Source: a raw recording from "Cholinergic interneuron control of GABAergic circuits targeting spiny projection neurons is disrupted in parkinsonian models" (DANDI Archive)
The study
The authors compare striatal circuits of healthy mice and Parkinson's disease models, asking how cholinergic interneurons, which release acetylcholine, act through GABAergic interneurons on spiny projection neurons.

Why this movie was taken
It is one of many repeated trials imaging electrically evoked acetylcholine release in control and model mice. This is a control male C57BL/6 mouse (mouse 2, slice 1, field 4, trial 2), in a live 280 µm sagittal slice. Two-photon imaging (920 nm) of GRAB-ACh3.0, a membrane sensor that brightens on binding extracellular acetylcholine. Left: fluorescence, fixed contrast. Right: dF/F against the 3 s before the pulse, -20% (black) to +150% (white), more heavily smoothed, dim pixels damped. The field is a 50 µm disc, 0.13 µm per displayed pixel; black corners and central dot are unscanned. 172 frames over 8.785 s (about 0.05 s apart). One electrical pulse is logged at 4.95 s, from a bipolar electrode outside the field. Three-frame smoothing blurs onset timing slightly; fine flicker is photon noise; motion and bleaching are uncorrected; orientation may be rotated or mirrored. No drug is named for this trial; no structures are labelled.

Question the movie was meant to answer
Does the sensor's fluorescence change around a single electrical pulse in control striatum and, if so, when, where and for how long?

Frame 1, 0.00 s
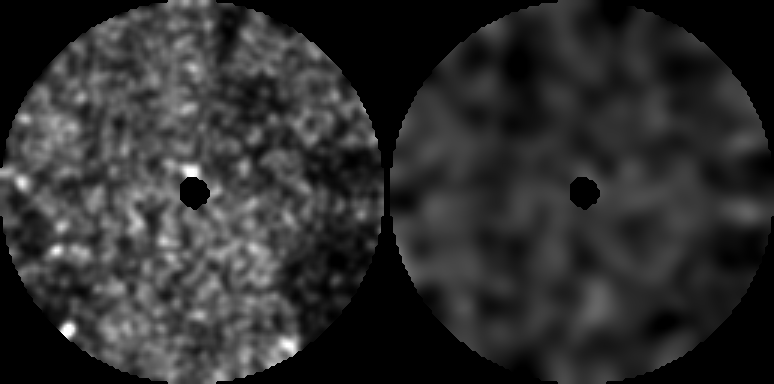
This patch of striatal neuropil is at rest, about five seconds before a pulse will drive its cholinergic axons. Cholinergic interneurons are only about 1-2% of striatal neurons, but from other work their axons branch densely, they fire spontaneously even in slices, and acetylcholinesterase clears what they release. Their acetylcholine acts on muscarinic receptors, and on nicotinic receptors carried by dopamine axons and certain GABAergic interneurons, the route by which they can inhibit spiny projection neurons (PMC9142149). The pulse should excite cholinergic axons directly, and perhaps also inputs that recruit them. GRAB-ACh3.0, built on a muscarinic M3 receptor scaffold, reports extracellular acetylcholine reaching the membranes that carry it, not the firing or the release sites themselves.

Sensor-bearing membranes fill most of the field as a fine, grainy mesh, as expected of tangled dendrites and axons. The dimmer areas, largest at one edge, hold little sensor and are probably cell bodies, a vessel or unlabelled tissue; the few bright spots may be sensor clusters or autofluorescent deposits. The field as a whole starts about 8% above the dF/F baseline, probably because the sensor is not yet bleached; a higher acetylcholine tone cannot be excluded. The mottling is consistent with photon noise, so no local release stands out. Because dF/F is relative, steady tonic acetylcholine could be present yet invisible here.

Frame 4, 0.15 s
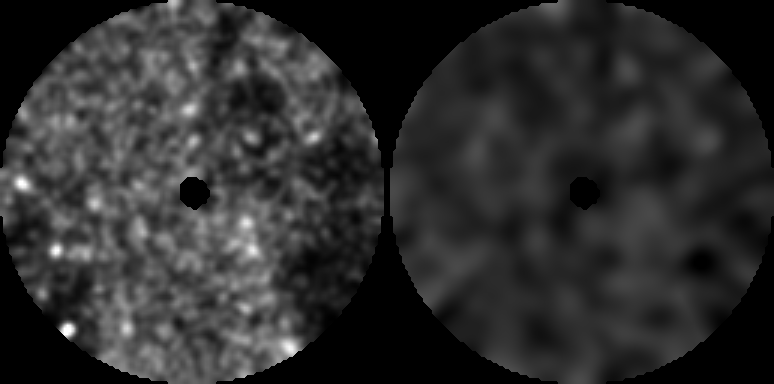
The tissue stays at rest, with no acetylcholine release that the sensor can resolve. The pale and dark patches in the dF/F map shift within 50-100 ms and are no larger than the flicker between neighbouring frames. The darkest one lies over the sensor-poor region, where few photons make the ratio unreliable, so it is not evidence of a local fall in acetylcholine. Any spontaneous firing of cholinergic axons here is probably too sparse or asynchronous, and its transmitter too quickly hydrolysed, to rise above this noise, although 0.15 s is a short sample for cells that typically fire only a few times per second.

Several bright spots persist in place, which fits fixed sensor clusters or autofluorescent deposits. The one beside the unscanned centre fades, but a single spot could be noise or slight movement. A rounded sensor-poor area, roughly 8-9 µm across, now stands out within the neuropil and is probably a neuronal cell body, whose interior would lack membrane sensor.

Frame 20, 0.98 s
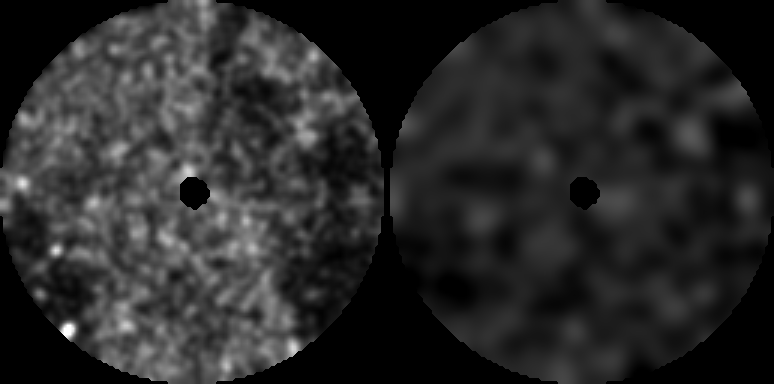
The striatal tissue remains at rest, with no acetylcholine transient the sensor can resolve through the first second. This strengthens the earlier reading: at the few spikes per second typical of cholinergic interneurons in slices, axons crossing this field have probably fired during this time. In a slice, with little to synchronise them, their releases would be scattered and quickly cleared, so they could be lost in the noise. Silence in this patch cannot be excluded.

The sensor as a whole has dimmed by about 5-6% since the start, smoothly and across the field. That is several times the frame-to-frame flicker, so it is real; early bleaching is the likeliest cause, although a gentle fall in tonic acetylcholine would look the same. The local dF/F pattern keeps reshuffling. The two pale patches now near the sensor-poor edge were not building up beforehand and have dark neighbours, so noise explains them better than local release.

The probable cell body and the brightest peripheral spots hold their positions, so the same tissue is still being sampled. Some spots within the neuropil have faded into the mesh, making them doubtful as fixed sensor clusters.

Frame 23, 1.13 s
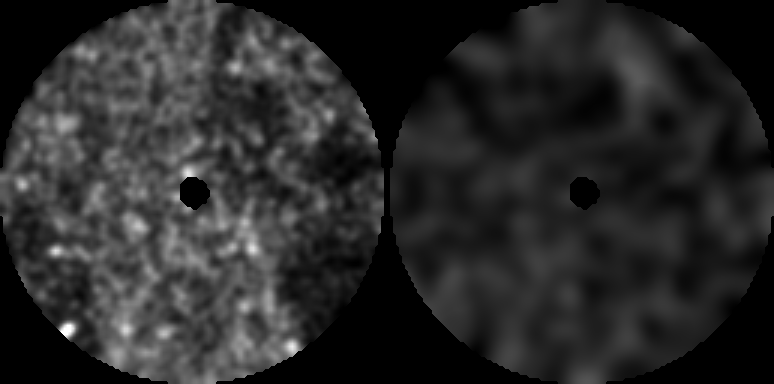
The striatal tissue is still at rest, with cholinergic axons producing no acetylcholine rise that the sensor can resolve. The two pale patches near the sensor-poor edge have faded within about 0.15 s, roughly the span of the three-frame smoothing. Noise smoothed in this way would behave just so, and nothing in their timing calls for a release event.

A pale streak now lies beside a dim, sensor-poor part of the neuropil. It emerged only in the last frame or two, while nearby tissue darkened, so it is probably noise as well. A brief local release is not excluded, since a small amount of acetylcholine might also be cleared within a few frames. The brightest peripheral spots stay in place, which argues against tissue drift.

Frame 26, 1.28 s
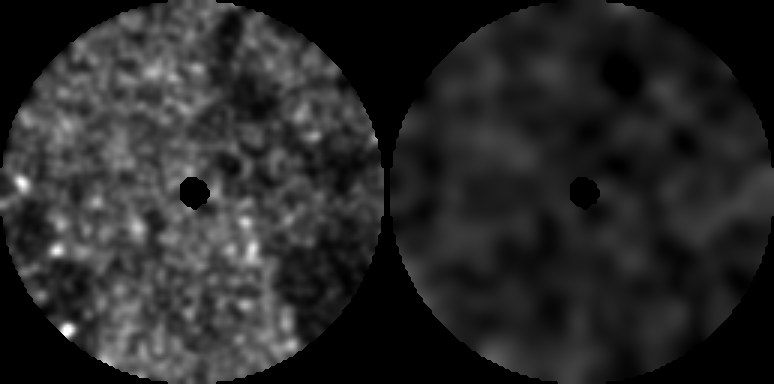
The striatal tissue remains at rest, and the streak flagged last time now looks like noise rather than acetylcholine release. It weakened within 50 ms, and by 100 ms the same stretch of neuropil had dropped below baseline, which a simple release and clearance would not do. The dark patch there is equally unlikely to be a real loss of tonic acetylcholine, since diffusion would blur so sharp and local a dip. It borders sensor-poor tissue, where low photon counts make the ratio unreliable.

A second faint pale area, in sensor-rich neuropil beside the unscanned centre, came and went within about 0.15 s, again about the span of the smoothing.

One peripheral spot has brightened while another on the opposite side has faded into the mesh. Photon noise is the likely reason: averaged over several frames, the mesh and its gaps keep the same pattern and position, so neither drift nor a change of focus is evident.

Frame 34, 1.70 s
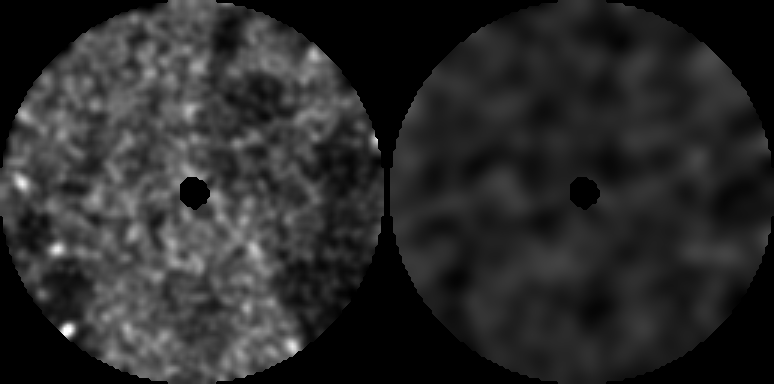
The striatal tissue stays at rest, with no acetylcholine rise the sensor can resolve, and the dF/F map ends as close to baseline as it began. A pale patch in neuropil at the margin of the field lasted about 0.1 s and was gone by 1.64 s, too brief to separate a small local release from smoothed noise. The dark patch by the sensor-poor tissue weakened, returned and faded again within about 0.2 s. Such flickering supports the earlier view that few photons, not a real dip in tonic acetylcholine, produced it.

The dim areas themselves persist, so they are real gaps in sensor-bearing membrane. The rounded ones, at 7-9 µm, could be off-centre sections through spiny projection neuron somata, typically 10-15 µm across. The largest, at the edge, could also be a myelinated fibre bundle, common in dorsal striatum, a possibility I omitted earlier.

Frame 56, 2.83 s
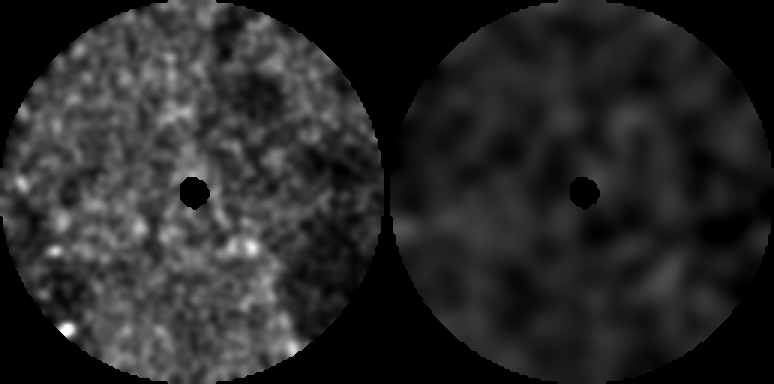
The striatal tissue stays at rest, with cholinergic axons producing no acetylcholine rise that the sensor can resolve. The clearest candidate is a pale patch at 2.26 s in neuropil bordering the sensor-poor edge, but it is absent about 0.2 s before and after. The neuropil there carries plenty of sensor, so scarce photons are not a special excuse, yet patches of this size and lifetime recur all over the field as smoothed noise would. A very small release could be missed. The pale streak near the same border at 2.83 s is too new to judge.

From 1.95 s these frames belong to the window that defines dF/F zero, so their average closeness to baseline is partly built in. The longer trend is more informative: the sensor has dimmed slowly and field-wide, from about 8% above this reference at the start to about 3% at 1 s and 1% now. A decline that is steep at first and then shallow fits bleaching, although it cannot by itself rule out a slow fall in tonic acetylcholine. The probable cell body and the larger sensor-poor areas persist, so the same tissue is still being sampled.

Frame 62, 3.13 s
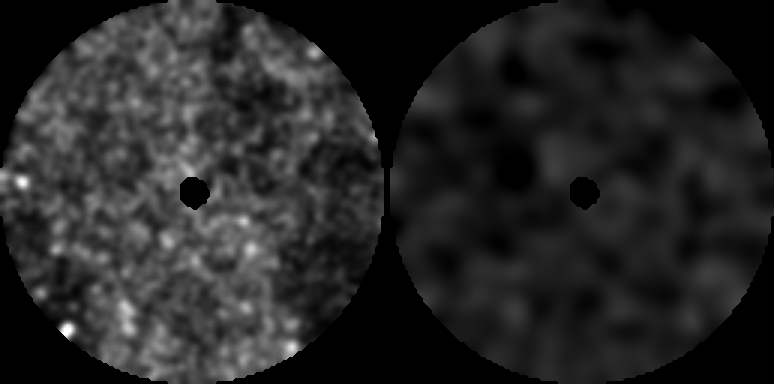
The striatal tissue stays at rest, with no acetylcholine rise the sensor can resolve. The streak left open at 2.83 s, by the sensor-poor border, had largely gone within 0.05 s, so noise is likelier than release. A spot in neuropil near the unscanned centre, clearest at 2.93 s, faded within about 0.1 s. A faint patch over the sensor-poor edge has lasted from 3.03 s, still only about the span of the smoothing.

A dark patch deepened from about 2.98 to 3.13 s in neuropil that does carry sensor, so the low photon counts I blamed for earlier dips cannot explain every one. A local pause in tonic acetylcholine is still unlikely, because diffusion should blur so small a dip and the surrounding neuropil does not share it. Ordinary noise fits better. The probable cell body looks less crisp in this frame, but the time-averaged mesh is unchanged and the brightest peripheral spot holds its place, so the tissue has not visibly moved.

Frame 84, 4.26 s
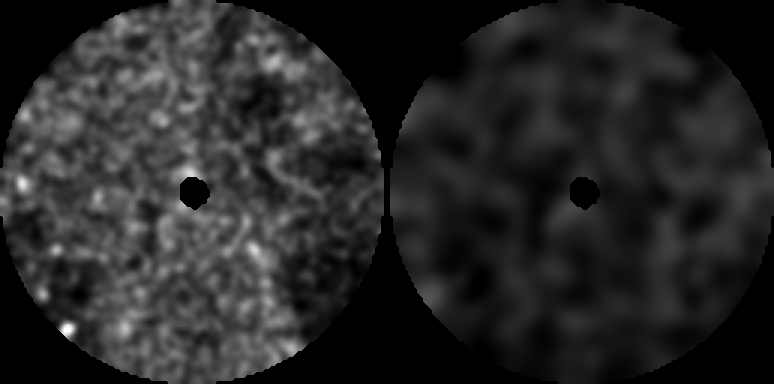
The striatal tissue stays at rest, with no acetylcholine rise the sensor can resolve less than a second before the pulse. The field-wide signal stays within about 2-3% of baseline in every frame of this interval, and local pale and dark patches come and go within a few frames. The deepest dip, at 3.90 s near a rounded sensor-poor area, has gone by 4.06 s, so noise fits better than a pause in tonic acetylcholine. No large synchronous release has occurred, so the pulse will probably meet cholinergic terminals not depressed by a recent burst, although scattered spontaneous firing remains possible.

At 4.26 s a thin, curved line about 8-9 µm long crosses the dimmer neuropil. It could be a sensor-bearing dendrite or axon, and a similar line is faintly suggested at 3.90 s, but it is too inconsistent to exclude chance alignment of noise. The larger sensor-poor areas and the brightest peripheral spot hold their places, so the same tissue is still being sampled.

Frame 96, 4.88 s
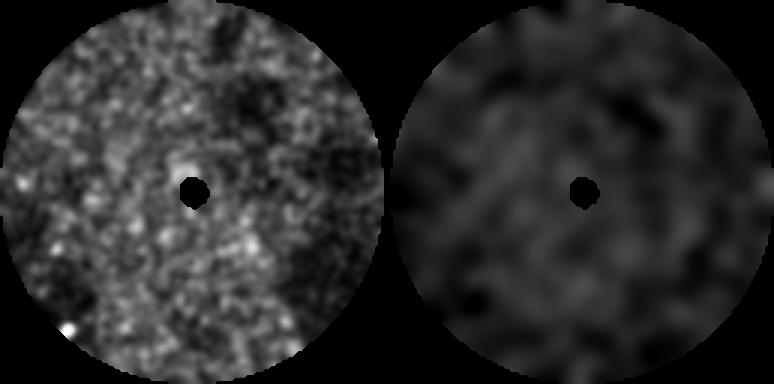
The striatal tissue stays at rest until about 4.83 s, with no acetylcholine rise the sensor can resolve. A deep dip by the rounded sensor-poor area at 4.68 s had largely gone 0.1 s later, and a small pale spot near the sensor-poor edge at 4.78 s was equally short-lived, so noise explains both.

At 4.88 s the neuropil within about 15 µm of the centre stands roughly 11% above its recent level, while the outer ring has hardly changed. The central rise is many times the usual frame-to-frame variation of that area, so it is probably the first trace of evoked acetylcholine rather than flicker. The logged pulse comes at 4.95 s, but three-frame smoothing mixes in part of the frame scanned during it. Direct excitation of cholinergic axons could release acetylcholine within milliseconds, with sensor activation lagging behind. The disc-shaped boundary suggests that the beam reached the centre after the pulse and the rim before it, rather than release confined to the centre.

The thin curved line at 4.26 s did not recur clearly, so it was probably aligned noise rather than a neurite.

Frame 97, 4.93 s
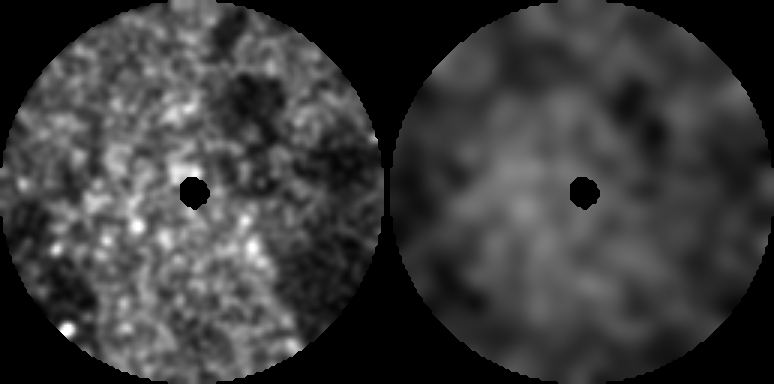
Cholinergic axons across this patch have almost certainly begun releasing acetylcholine together in response to the pulse. GRAB-ACh3.0 fluorescence rises within one frame to roughly 35-45% above baseline in the neuropil within about 13 µm of the centre, but only about 12-25% toward the margins. This growth confirms the central paling at 4.88 s as the first trace of the response. The apparent lead over the pulse at 4.95 s fits the three-frame smoothing, not release beforehand.

So fast a rise suggests near-synchronous release from many terminals, probably by direct axonal excitation, though recruited inputs cannot be excluded. The centre's lead is probably not biological: it has a circular boundary about 15 µm from the centre, and the same disc leads in three other control fields. A beam that scans from rim to centre, with the pulse arriving part-way through the frame, would produce it. The acetylcholine itself may have risen everywhere at once.

The raw mesh brightens too, while the rounded sensor-poor area stays dark, arguing against a uniform electrical artefact. The strongest patches beside the unscanned centre need not be release hotspots, because sampling time, sensor density and noise also shape the pattern.

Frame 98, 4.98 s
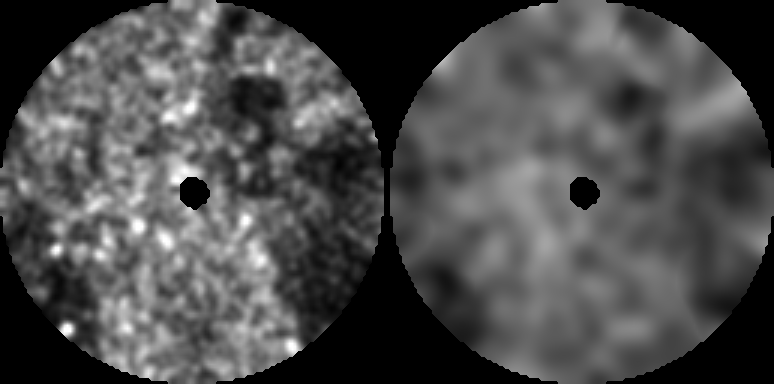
Acetylcholine is still raising the sensor signal across this patch, and most sensor-rich neuropil now stands about 40-60% above baseline. Neuropil near the margins has largely caught up, at about 40% against 50% around the centre. A strip between the rounded sensor-poor area and the edge reaches roughly 70-80%, though noise could account for much of its excess over its neighbours.

The more even response supports near-synchronous release from many cholinergic terminals. The centre's earlier lead needs no hotspot or diffusing front: the rim was probably scanned before the pulse in that frame and the centre after it, and the rim has now had its first full exposure.

The rise over three frames need not mean continuing release: smoothing would spread even an abrupt step this way, and sensor activation adds its own lag while transmitter may already be clearing. The rounded area and sensor-poor edge remain dark in absolute terms, as expected where little membrane carries sensor.

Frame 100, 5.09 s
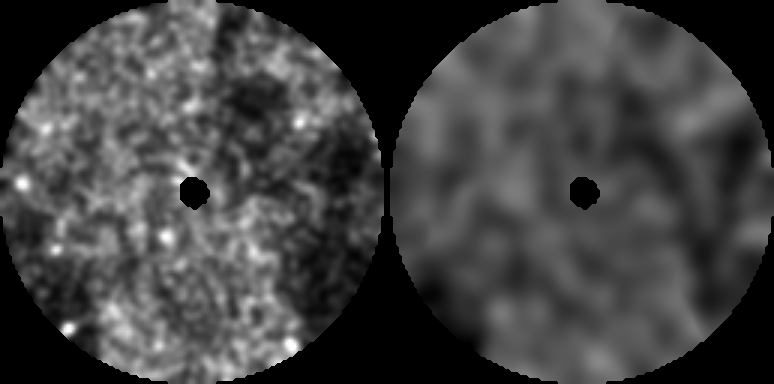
Acetylcholine release across this patch has probably ended, and clearance is now winning. Around the centre the sensor already dims between 4.98 and 5.03 s, from about 52% to 42%, while the margins still climb from about 42% to 48%; by 5.09 s both are falling, to about 30-36%. The two zones follow nearly the same curve, offset by about a frame as rim-first scanning would produce, so the field-wide plateau from 4.98 to 5.03 s is not a sustained release. A single pulse should evoke only a brief burst, after which acetylcholinesterase and diffusion remove transmitter. Free acetylcholine has probably fallen further than the sensor shows, because bound sensor takes time to let go. Muscarinic autoreceptors could also restrain further release, but this trial cannot test that.

The dimming is widespread, so noise cannot explain it. The patch beside the unscanned centre and the strip near the edge both fade but remain relatively pale. Because smoothing makes neighbouring frames share data, that persistence alone is only weak evidence for local differences in release.

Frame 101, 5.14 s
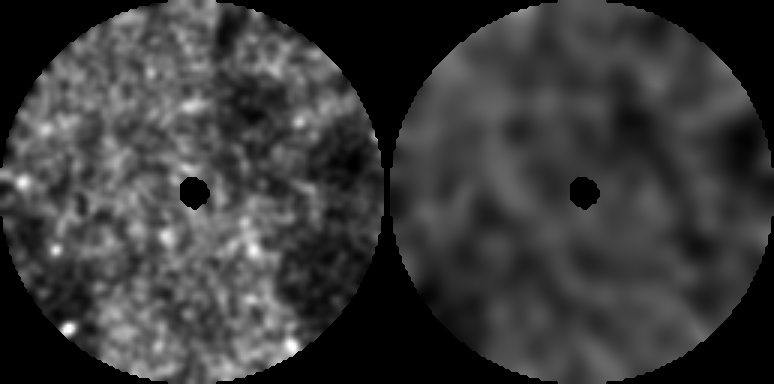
Clearance of acetylcholine continues across this patch, and the sensor is now letting go of transmitter widely. Most sensor-rich neuropil has fallen to roughly 15-35% above baseline by 5.14 s, about half its level near 4.98 s. With no sign of a second rise, hydrolysis by acetylcholinesterase and diffusion probably outpace any remaining release.

Halving in about 0.16 s means that the sensor itself must unbind at least this fast, so the trace sets an upper limit on how long acetylcholine stayed high. In other striatal slices, a drug that inhibits acetylcholinesterase lengthens the evoked GRAB-ACh3.0 signal without raising its single-pulse peak (PMC13449880), so the enzyme probably helps set this decay. One untreated trial cannot divide it between hydrolysis, diffusion and unbinding.

The strip near the edge has lost most of its lead, but the neuropil beside the unscanned centre stays somewhat paler than its surroundings. The uneven pattern partly recurs between 4.98 s and now, frames that share no data, so it is not all noise. It may reflect local release, but sensor density and background could do the same. The dark band running from the rounded sensor-poor area persists, probably reflecting sparse sensor and damping rather than faster clearance.

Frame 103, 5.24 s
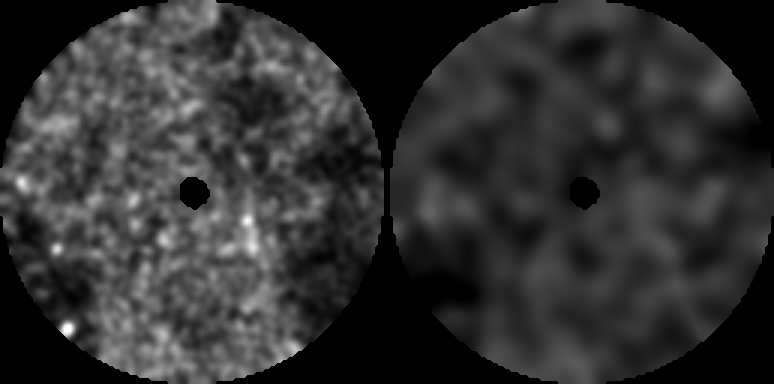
Acetylcholine clearance is now well advanced, with most sensor-rich neuropil down to roughly 5-25% above baseline about 0.3 s after the pulse. The fall continues through 5.19 s without a rebound, which favours one brief release episode; a weak late component from recruited cholinergic interneurons could still be hidden in the decay. Free acetylcholine may already be near its resting level, with much of the remaining signal coming from sensor that has yet to unbind. If so, nicotinic receptors on GABAergic interneurons would see a shorter pulse than this trace suggests.

The dimming is broad, but the remaining signal is breaking into patches, some already at baseline. As the shared response shrinks, noise accounts for more of the pattern, so these patches need not mark uneven clearance. One near the margin stays paler throughout, yet the smoothed end frames still share data. The deepening dark area over sensor-poor tissue is likewise weak evidence of acetylcholine falling below its resting level.

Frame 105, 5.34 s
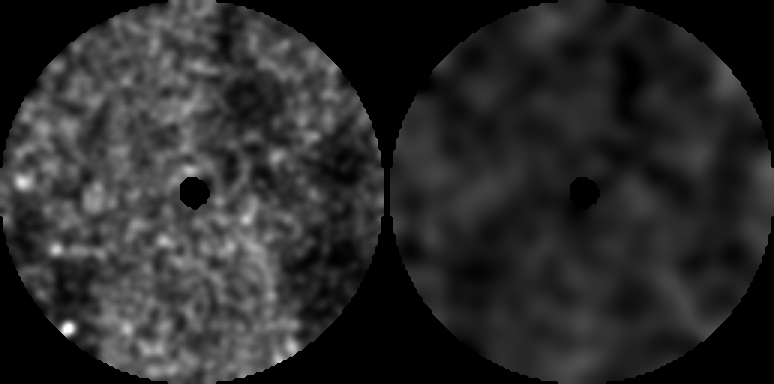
The sensor has nearly returned to rest about 0.4 s after the pulse, as acetylcholine clearance finishes and remaining bound transmitter lets go. Most sensor-rich neuropil dims through 5.29 s, averaging about 6% above baseline, to about 3% by 5.34 s, with patches from roughly 0 to 15%. The fall since the peak is close to a single exponential, losing half of what remains about every 0.11 s. With no renewed rise, one brief release episode still explains the response best, and any late release from recruited cholinergic interneurons must be weak. A small residual signal cannot yet be separated from noise, so full recovery needs later frames.

The deep dip over sensor-poor tissue near one edge has largely gone, supporting noise rather than acetylcholine falling below its resting level. Another dark band has deepened beside the rounded sensor-poor area, where low photon counts again make a real dip doubtful. The paler patch at the opposite margin has outlasted the smoothing while shrinking toward the rim; slower local clearance is possible, but noise at the rim could do the same.

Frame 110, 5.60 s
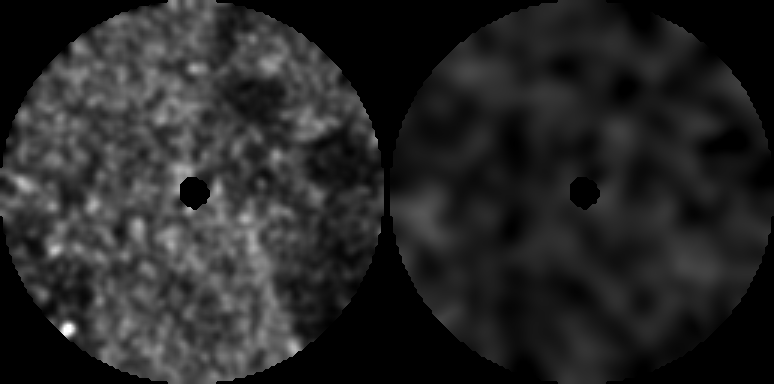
Acetylcholine in this patch is back at, or within noise of, its resting level by about 0.65 s after the pulse. The decline has flattened: sensor-rich neuropil averages only 1-2% above baseline at 5.39 s and lies within about 2% of it from then on. No second rise follows, so any late release from recruited cholinergic interneurons was too weak or asynchronous to resolve. In other work, a spike in one cholinergic interneuron can silence its neighbours for about 300 ms through GABAergic cells (PMC7547109). No widespread undershoot shows here over that span, but a pause could be hidden if tonic acetylcholine contributes little to the sensor signal.

The marginal patch I thought might clear slowly fades by 5.50 s, leaving little support for lasting local acetylcholine. Neuropil along the sensor-poor border turns paler from 5.45 s and stays so for about four frames, a little longer than the smoothing alone. It is confined to one band and no larger than patches seen at rest, so noise is likelier than renewed release.

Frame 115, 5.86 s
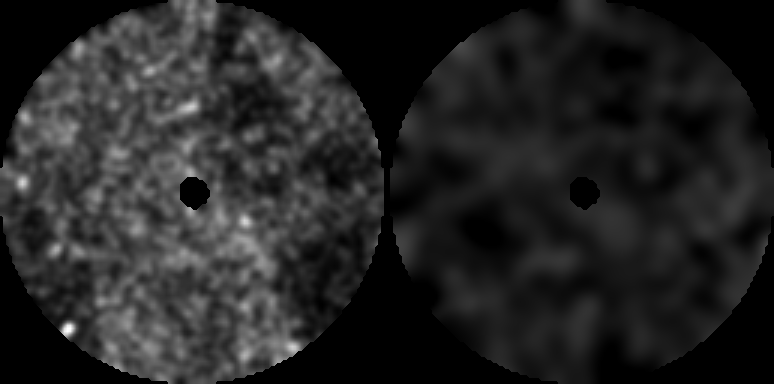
Acetylcholine in this patch has stayed within noise of its resting level through about 0.9 s after the pulse. Sensor-rich neuropil remains close to baseline, with no second rise. A field-wide dip of 2-3% in the last frame is no larger than one seen at rest near 4.5 s, so it is not evidence of a pause in cholinergic firing. Resting acetylcholine need not mean recovered terminals, and a single pulse cannot test recovery. In other striatal slices, one cholinergic interneuron activated every 5 s released acetylcholine reliably each time (PMC10611775), so any lasting depression is probably over within seconds.

One dark patch, in neuropil that carries sensor, persists from about 5.70 s, longer than the smoothing alone explains. A local loss of tonic acetylcholine is still unlikely, because neighbouring neuropil stays near baseline and diffusion should blur the dip. With so many patches fluctuating, an occasional one should last this long by chance. The paler neuropil along the sensor-poor border weakens and changes shape, adding no support for renewed release.

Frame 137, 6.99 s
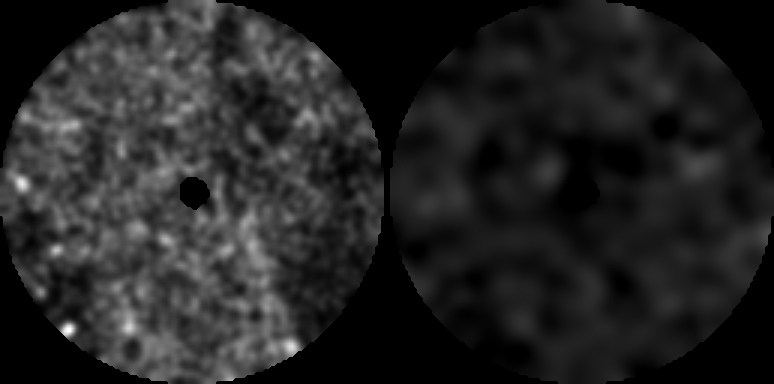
Acetylcholine in this patch shows no further resolvable change until about 2 s after the pulse, so its release and clearance look like a single, completed episode. The field average drifts to about 3-4% below baseline, continuing the slow dimming that began before the pulse, so bleaching explains it better than acetylcholine falling below its resting level. In other work, a pause in cholinergic interneuron firing can be followed by rebound firing (PMC7547109). No frame here contains a rebound synchronous enough to resolve, although scattered spikes could resume unseen.

The dark patch that had lasted from about 5.70 s is gone by 6.06 s, which further weakens the case for a local loss of tonic acetylcholine. Pale patches beside the unscanned centre at 6.01-6.06 s and over sensor-poor tissue at 6.42 s soon disappear. Another at the sensor-poor margin, at 6.63-6.78 s, shifts and fades by 6.99 s; few photons explain it better than release. The brightest peripheral spots and larger sensor-poor areas persist, so the same tissue is still being sampled.

